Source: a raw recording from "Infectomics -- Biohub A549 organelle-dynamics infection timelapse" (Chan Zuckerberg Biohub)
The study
Live A549 human lung adenocarcinoma cells carrying fluorescent reporters are filmed on a light-sheet and label-free microscope, either uninfected or with dengue virus (MOI 5). The collection records organelle and marker dynamics during infection; with this marker there are 9 uninfected and 45 dengue fields.

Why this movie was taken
It is one uninfected control field (well A1, no virus or vehicle added), a baseline for the dengue wells. Nobody chose it for what it shows, and it may be uneventful. Left: fluorescence, green = G3BP1 (cytosolic; gathers in stress granules), magenta = pAL40 (viral infection reporter). From general knowledge, not the record, such sensors are anchored in the endoplasmic reticulum and enter the nucleus once cut by the viral protease. Right: label-free phase of the same field, one plane. 67 frames, 30 min apart, from about 5 to 38 h after the other wells were infected; 0.227 µm per pixel. Fluorescence is a projection that may not span the whole cell depth, shown at fixed contrast with gamma 0.7; the brightest parts can saturate. Bleaching, drift and focus are uncorrected. Fields of one well may overlap.

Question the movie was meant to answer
Without virus, how do the distributions of G3BP1 and the reporter, and cell shape, number and behaviour, change or stay the same over this period?

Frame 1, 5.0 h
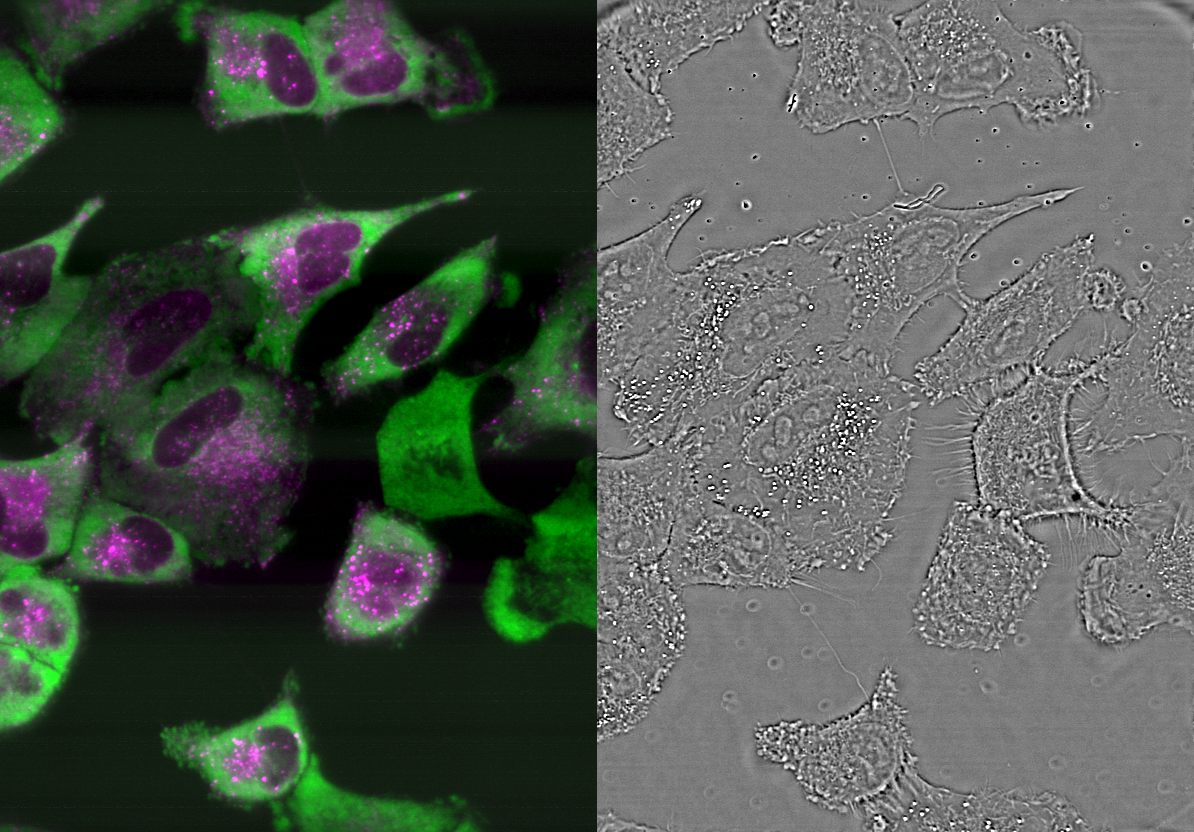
These A549 lung carcinoma cells are unstressed, and they form a loose, subconfluent layer with room to migrate and divide. G3BP1 is an RNA-binding protein that normally stays dispersed in the cytosol. When translation initiation stalls and untranslated mRNA accumulates, it condenses with that RNA into stress granules. Here it fills the cytoplasm smoothly and is excluded from interphase nuclei, with no obvious granules. It looks fainter in the broad, flat cells, probably because they are thin, although expression may also differ. The angular cell is the exception: G3BP1 runs through its middle, leaving only a faint irregular patch, and it sits on retraction fibres, so it is probably in mitosis with its envelope broken down.

The pAL40 reporter should stay on ER membranes until a viral protease frees it to enter the nucleus. With no virus present, it forms a thin rim around several nuclei, as expected for a protein in the ER and the nuclear envelope continuous with it, plus haze and puncta beside the nucleus. The puncta are more compact than an ER network, so some reporter may be in lysosomes or aggregates. Weak signal over nuclei may be a baseline pool or out-of-focus light, so it alone cannot mean infection. A few cells, including the angular one, show almost no reporter.

Refractile granules, possibly lipid droplets or lamellar bodies, cluster near the nuclei of the flat cells. The control tests whether these distributions hold as cells move, divide and crowd.

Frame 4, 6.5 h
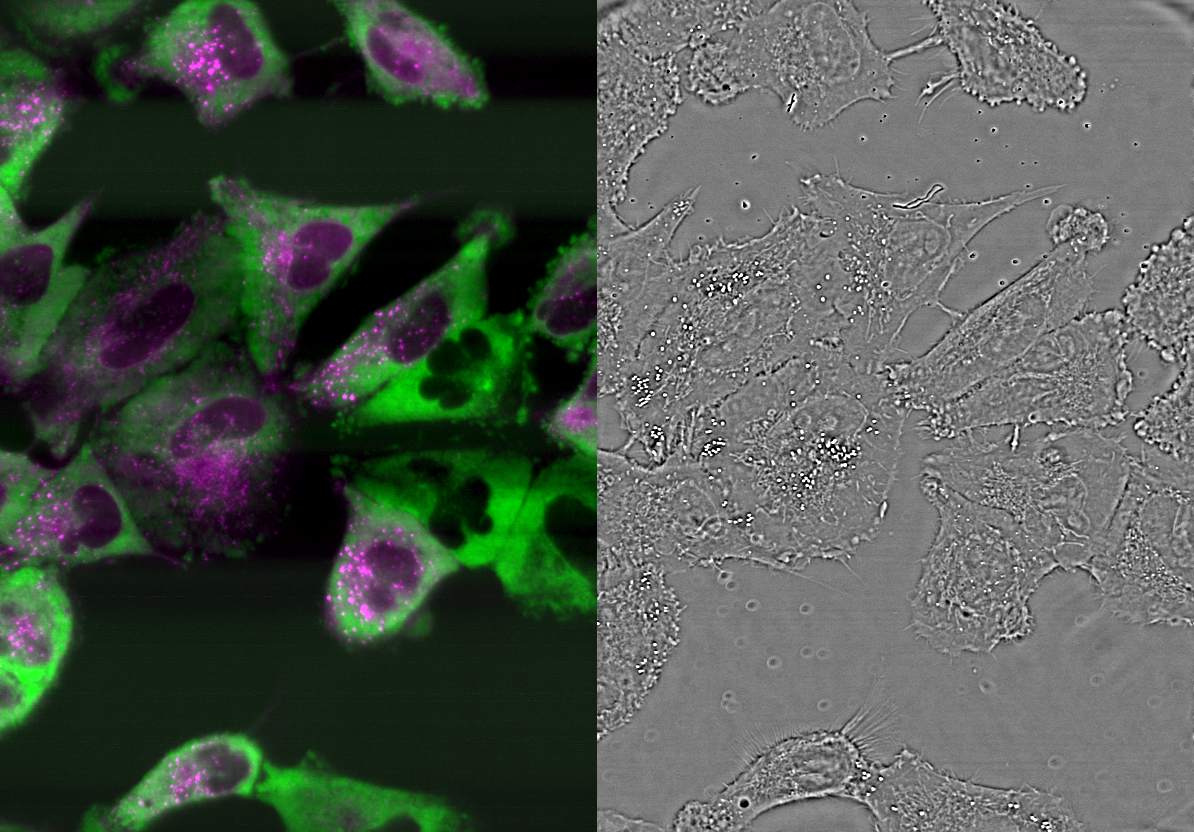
The angular cell has divided, and its two daughters are spreading and rebuilding nuclei. Two daughters were present by 5.5 h, and sharp G3BP1-free compartments appeared by 6.0 h, as re-formed envelopes shut the protein out. That confirms its retraction fibres and missing nuclear void as signs of mitosis.

Both daughters now hold several rounded lobes instead of one oval nucleus. Chromosomes may have been enclosed in separate groups after lagging or mis-segregating, although newly formed nuclei can be lobed briefly. Neither daughter has much reporter, consistent with inherited low expression.

At the field edge, a reporter-bearing cell rounded up at 6.0 h and two blebbing cells now lie there, probably another division. The upper pair has pulled apart, leaving thin tethers. G3BP1 beads at the daughters' margins are probably blebs or ruffles, so no stress granules are evident, and reporter puncta remain cytoplasmic.

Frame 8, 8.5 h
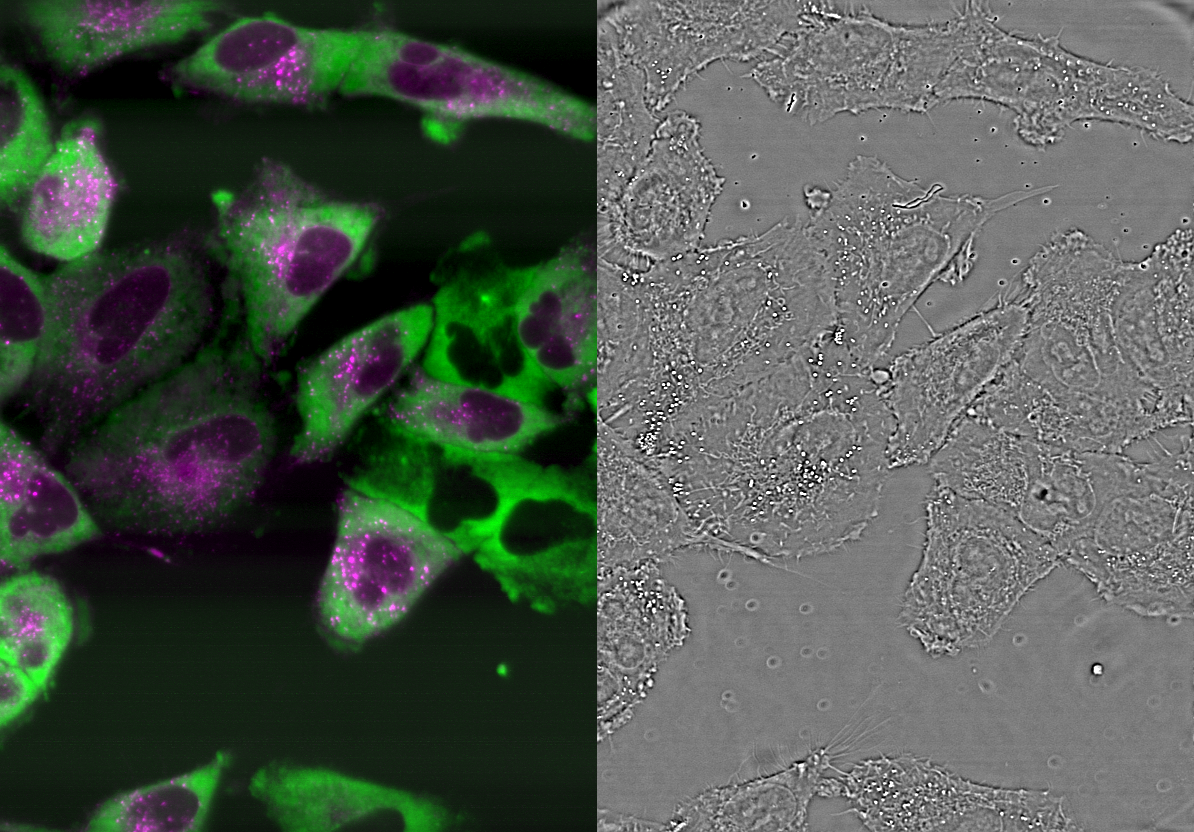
The two G3BP1-rich sisters are remodelling their nuclei differently as they flatten. The lower sister's lobes have drawn together into one broad compartment that is still indented. The upper sister still has separate lobes around a pocket of cytoplasm three hours after division, which fits mis-segregated chromosomes or a ring-shaped nucleus folded around the cell centre, though without a DNA marker neither can be confirmed.

A single G3BP1 focus sits in that pocket. It was faintly visible at 6.5 h and is sharp by 8.0–8.5 h, with no matching reporter spot, so it is not overlapping reporter. Phase granules gather around the same pocket, so the focus may lie near the cell centre; it could be a small condensate or locally thick cytoplasm. Stress granules usually form as many scattered foci, so this is not evidence of a stress response.

The two blebbing edge cells stopped blebbing and spread by 7.0 h, supporting a recent division. Both carry reporter puncta; one wedged between the G3BP1-rich sisters, while the other's nucleus became more lobed. The upper pair has regained contact, and a compact reporter-rich cell has moved into open space. Reporter localisation is otherwise unchanged, as expected without viral protease.

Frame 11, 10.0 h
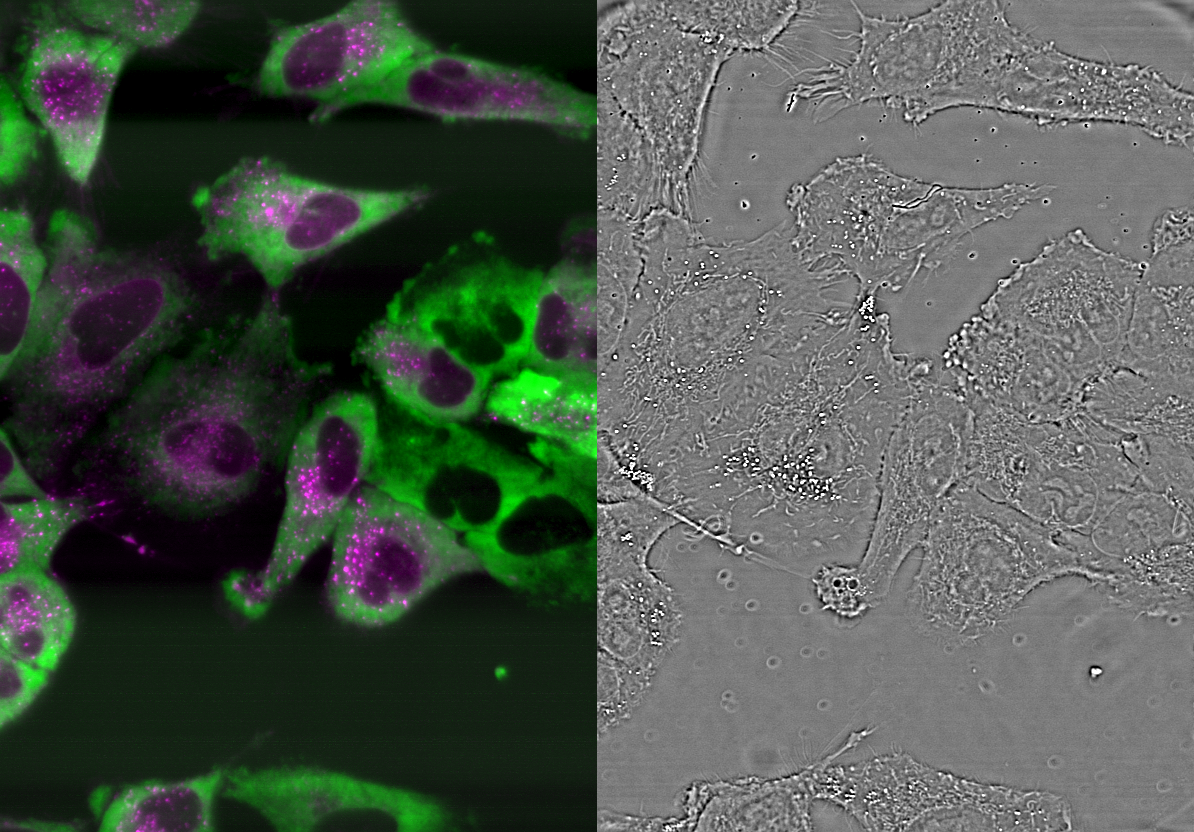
The cells are migrating and changing contacts, with no sign of stress. The spindle-shaped cell beside the G3BP1-rich sisters pushed out a process away from them, ending in a swollen, vacuolated tip by 9.5 h. By 10.0 h its nucleus had followed and the opposite end had let go of the upper sister, the usual cycle of protrusion, nuclear translocation and rear release. The vacuoles could be macropinosomes taken up by ruffles, but this is a guess. The reporter-rich cell that had entered open space stretched toward the flat cells, then drew back.

The upper sister's nucleus stays lobed and its G3BP1 focus now looks more diffuse. The lower sister's nucleus is now clearly notched.

A neighbour with very strong G3BP1 signal has squeezed between the sisters; thickness or high expression could explain this near-saturating signal. Elsewhere G3BP1 remains dispersed. Reporter puncta move with the cytoplasm; those overlying a flat cell's nucleus probably lie above or below it, so they do not show nuclear entry.

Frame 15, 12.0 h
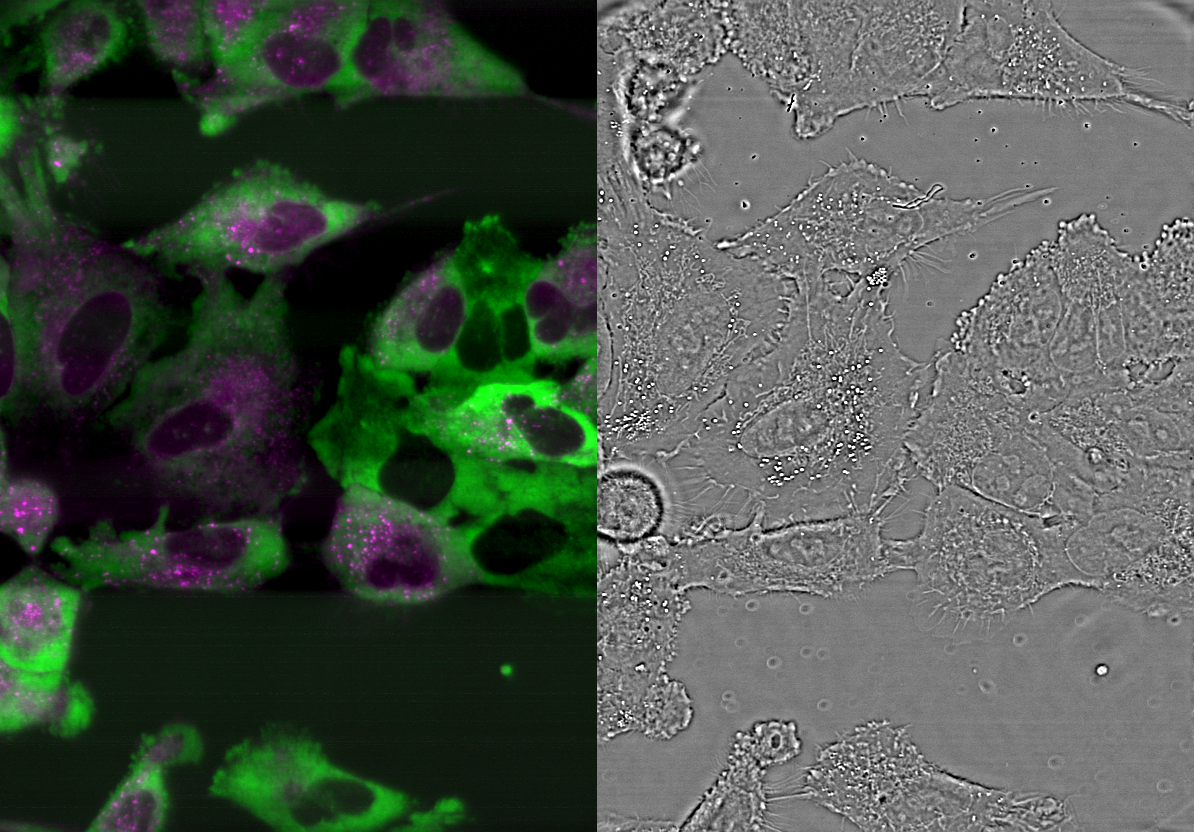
The layer keeps dividing and rearranging, with no sign of stress. At the upper edge, one cell was round at 10.5 h and replaced by two blebbing, spreading cells by 11.0 h. The tapered cell below it rounded on retraction fibres at 11.5 h, and two refractile bodies lie there at 12.0 h, probably new daughters. A reporter-bearing cell on the near side has just rounded too, consistent with mitotic entry. These rounded cells may extend beyond the fluorescence projection, so their weak or missing signal need not mean protein loss.

The spindle-shaped cell moved off and now lies along the flat cells' margin. As it left, the lower G3BP1-rich sister spread a ruffling lamella into the gap, and its nuclear notch closed by about 11.0 h, so the notch was reversible. The upper sister's nucleus, squeezed between neighbours, now appears as two elongated lobes. Its small G3BP1 focus remains isolated, not a stress-granule field, and reporter puncta stay cytoplasmic.

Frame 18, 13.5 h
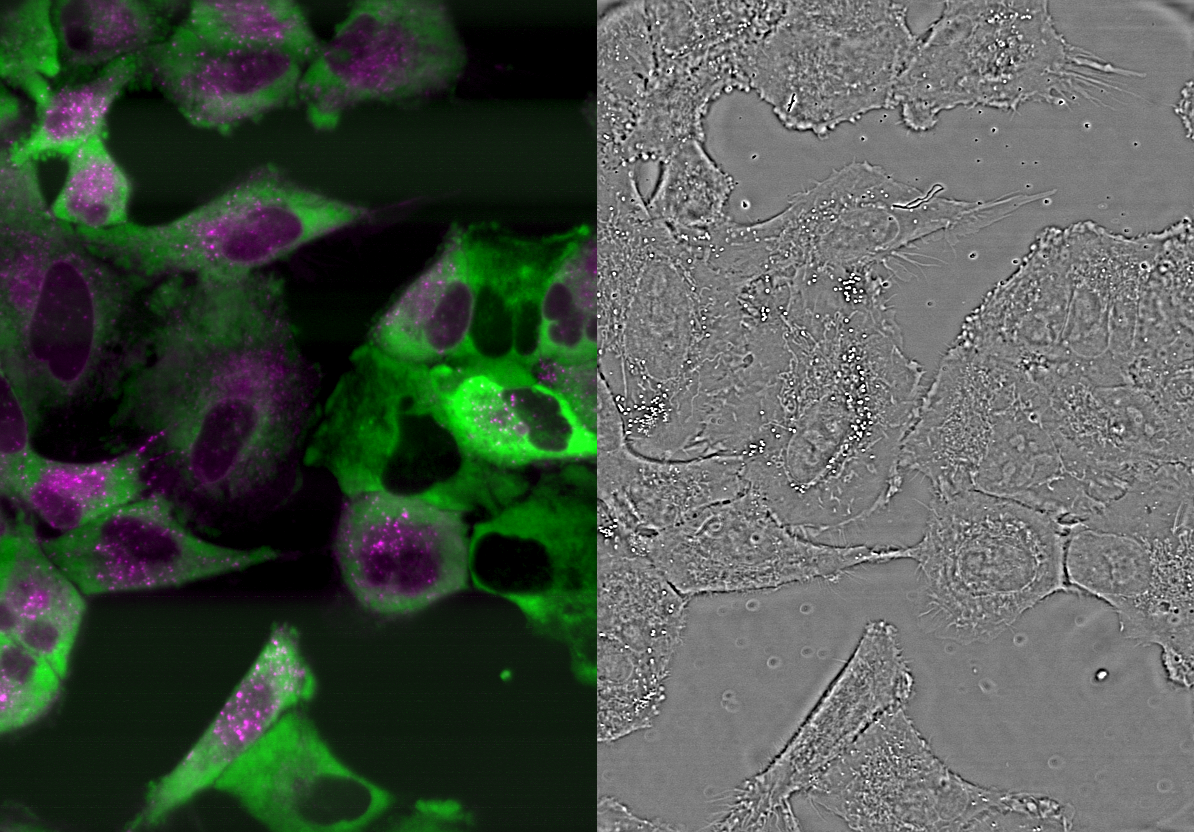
The cells are completing mitosis and returning to their spread interphase form, with no stress response. The two refractile bodies at the upper edge were daughters, as suspected: they stayed rounded with blebbing margins at 12.5 h, spread one after the other, and by 13.5 h were flat and still touching. The rounded reporter-bearing cell also flattened by 13.0 h; a possible sister lay at the field edge, so its division is likely but unconfirmed. Reporter over the compact daughters' centres probably reflects overlapping cytoplasm, since a separate nuclear outline reappears as the edge cell spreads.

In the central flat cell, the nucleus turned by roughly 30°, nearly all of it between 12.5 and 13.0 h, and the refractile granules lined up along one flank. Microtubule motors or actin flow can rotate nuclei in other cells. The spindle-shaped cell's body moved away from its reporter-rich neighbour, drawing their contact into a thin tail. Below, a migrating cell's blebby front smoothed as it elongated into open space.

The lower G3BP1-rich sister's nucleus is notched again, so its rounding was temporary. G3BP1 remains dispersed.

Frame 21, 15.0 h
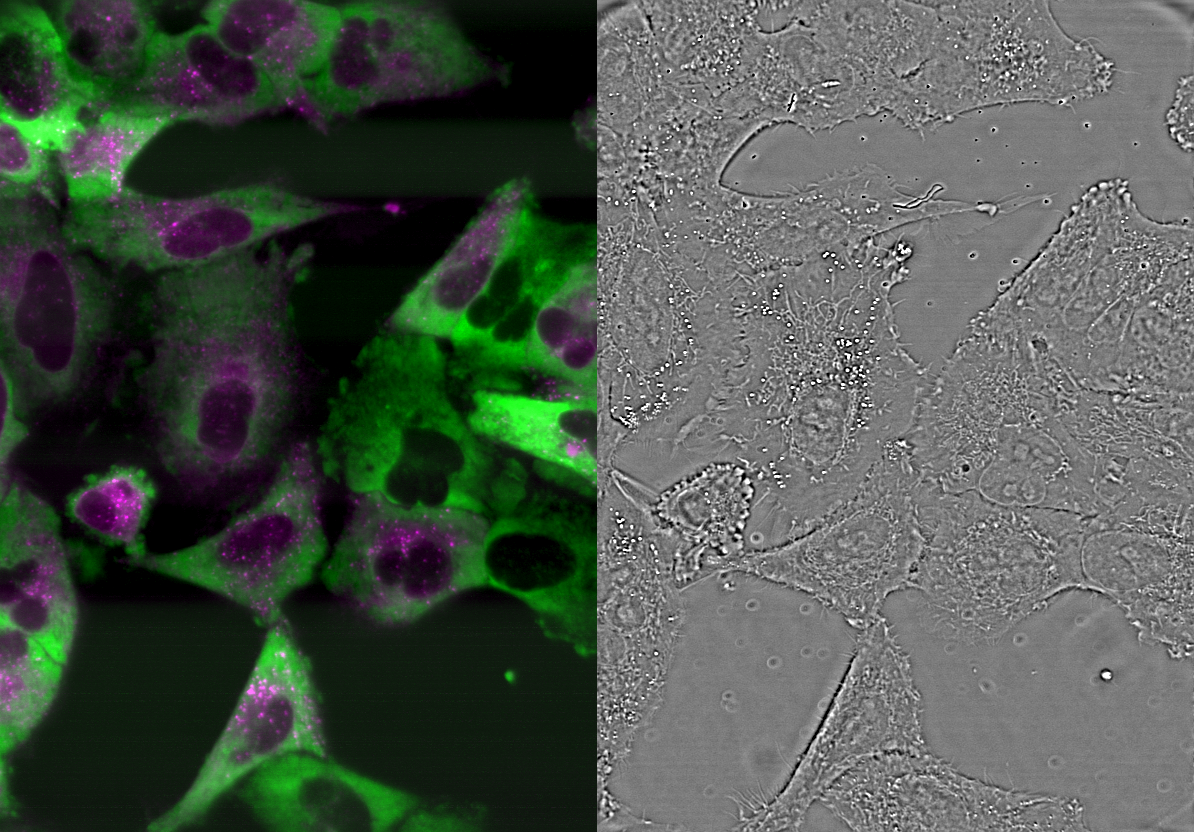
The cells are again trading contacts through protrusion and retraction, with no stress response. The spindle-shaped cell reversed: it detached from its left-hand neighbours by 14.0 h, moved back along its thin tail and, by 15.0 h, spread a broad lamella against the reporter-rich cell it had been leaving. The migrating cell below has extended up to meet it.

The punctate cell it abandoned contracted onto retraction fibres by 14.5 h and remains compact and blebbing. Mitotic entry, strong cortical contraction and early death all remain possible; its brighter signal probably reflects thickness.

On the flat cells' upper margin, a reporter-rich, G3BP1-poor swelling formed in a thin cell extension and shifted back toward the body, possibly membrane being withdrawn. The central flat nucleus rotated further and its granules gathered largely above it.

The lower G3BP1-rich sister's nucleus smoothed, then became more deeply lobed, so its shape keeps changing. G3BP1 stays dispersed, and reporter puncta remain mainly cytoplasmic.

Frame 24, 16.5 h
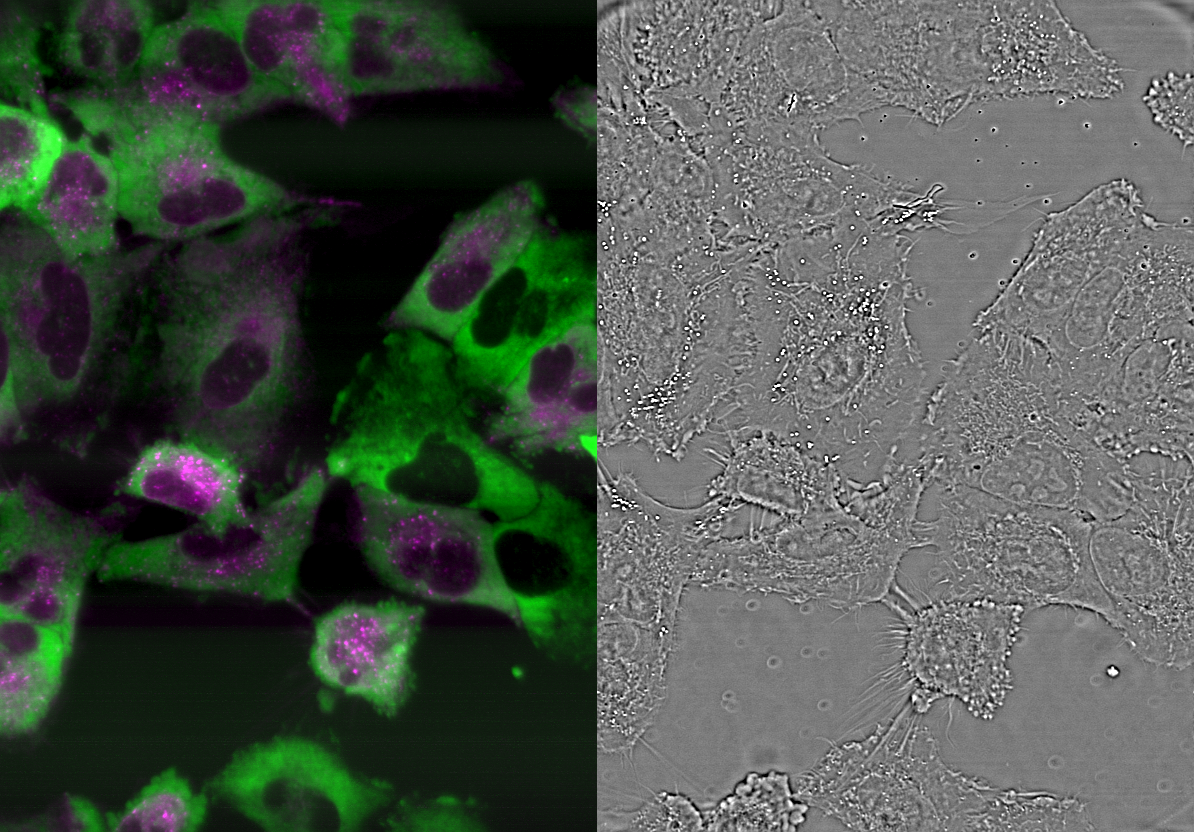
The migrating cell below the spindle-shaped cell has completed a rapid advance. It put out a ruffling side lobe at 15.5 h and its nucleus elongated with the body as it extended forward by 16.0 h. By 16.5 h its long rear had released, leaving a compact body on retraction fibres and a small G3BP1-containing remnant behind. Stored tension and actomyosin contraction probably drove that recoil. The crowded puncta over its centre probably reflect its thicker shape.

The punctate cell re-spread by 15.5 h, then crept along the spindle-shaped cell's margin. It remains a single cell with a clear G3BP1-free nucleus, so its earlier rounding was most likely a contractile episode rather than mitotic entry or death. Meanwhile, the spindle-shaped and reporter-rich cells drew apart, opening a gap. At the lower edge, a blebbing reporter-bearing cell came into view at 16.0 h, with a second blebbing body beside it by 16.5 h; they could be new daughters, but no rounded parent was seen.

The lower G3BP1-rich sister's nucleus smoothed into a broad, shallowly notched shape. The very bright G3BP1 cell mostly left the field, so its disappearing signal is not protein loss. G3BP1 elsewhere remains dispersed, and reporter stays mainly cytoplasmic.

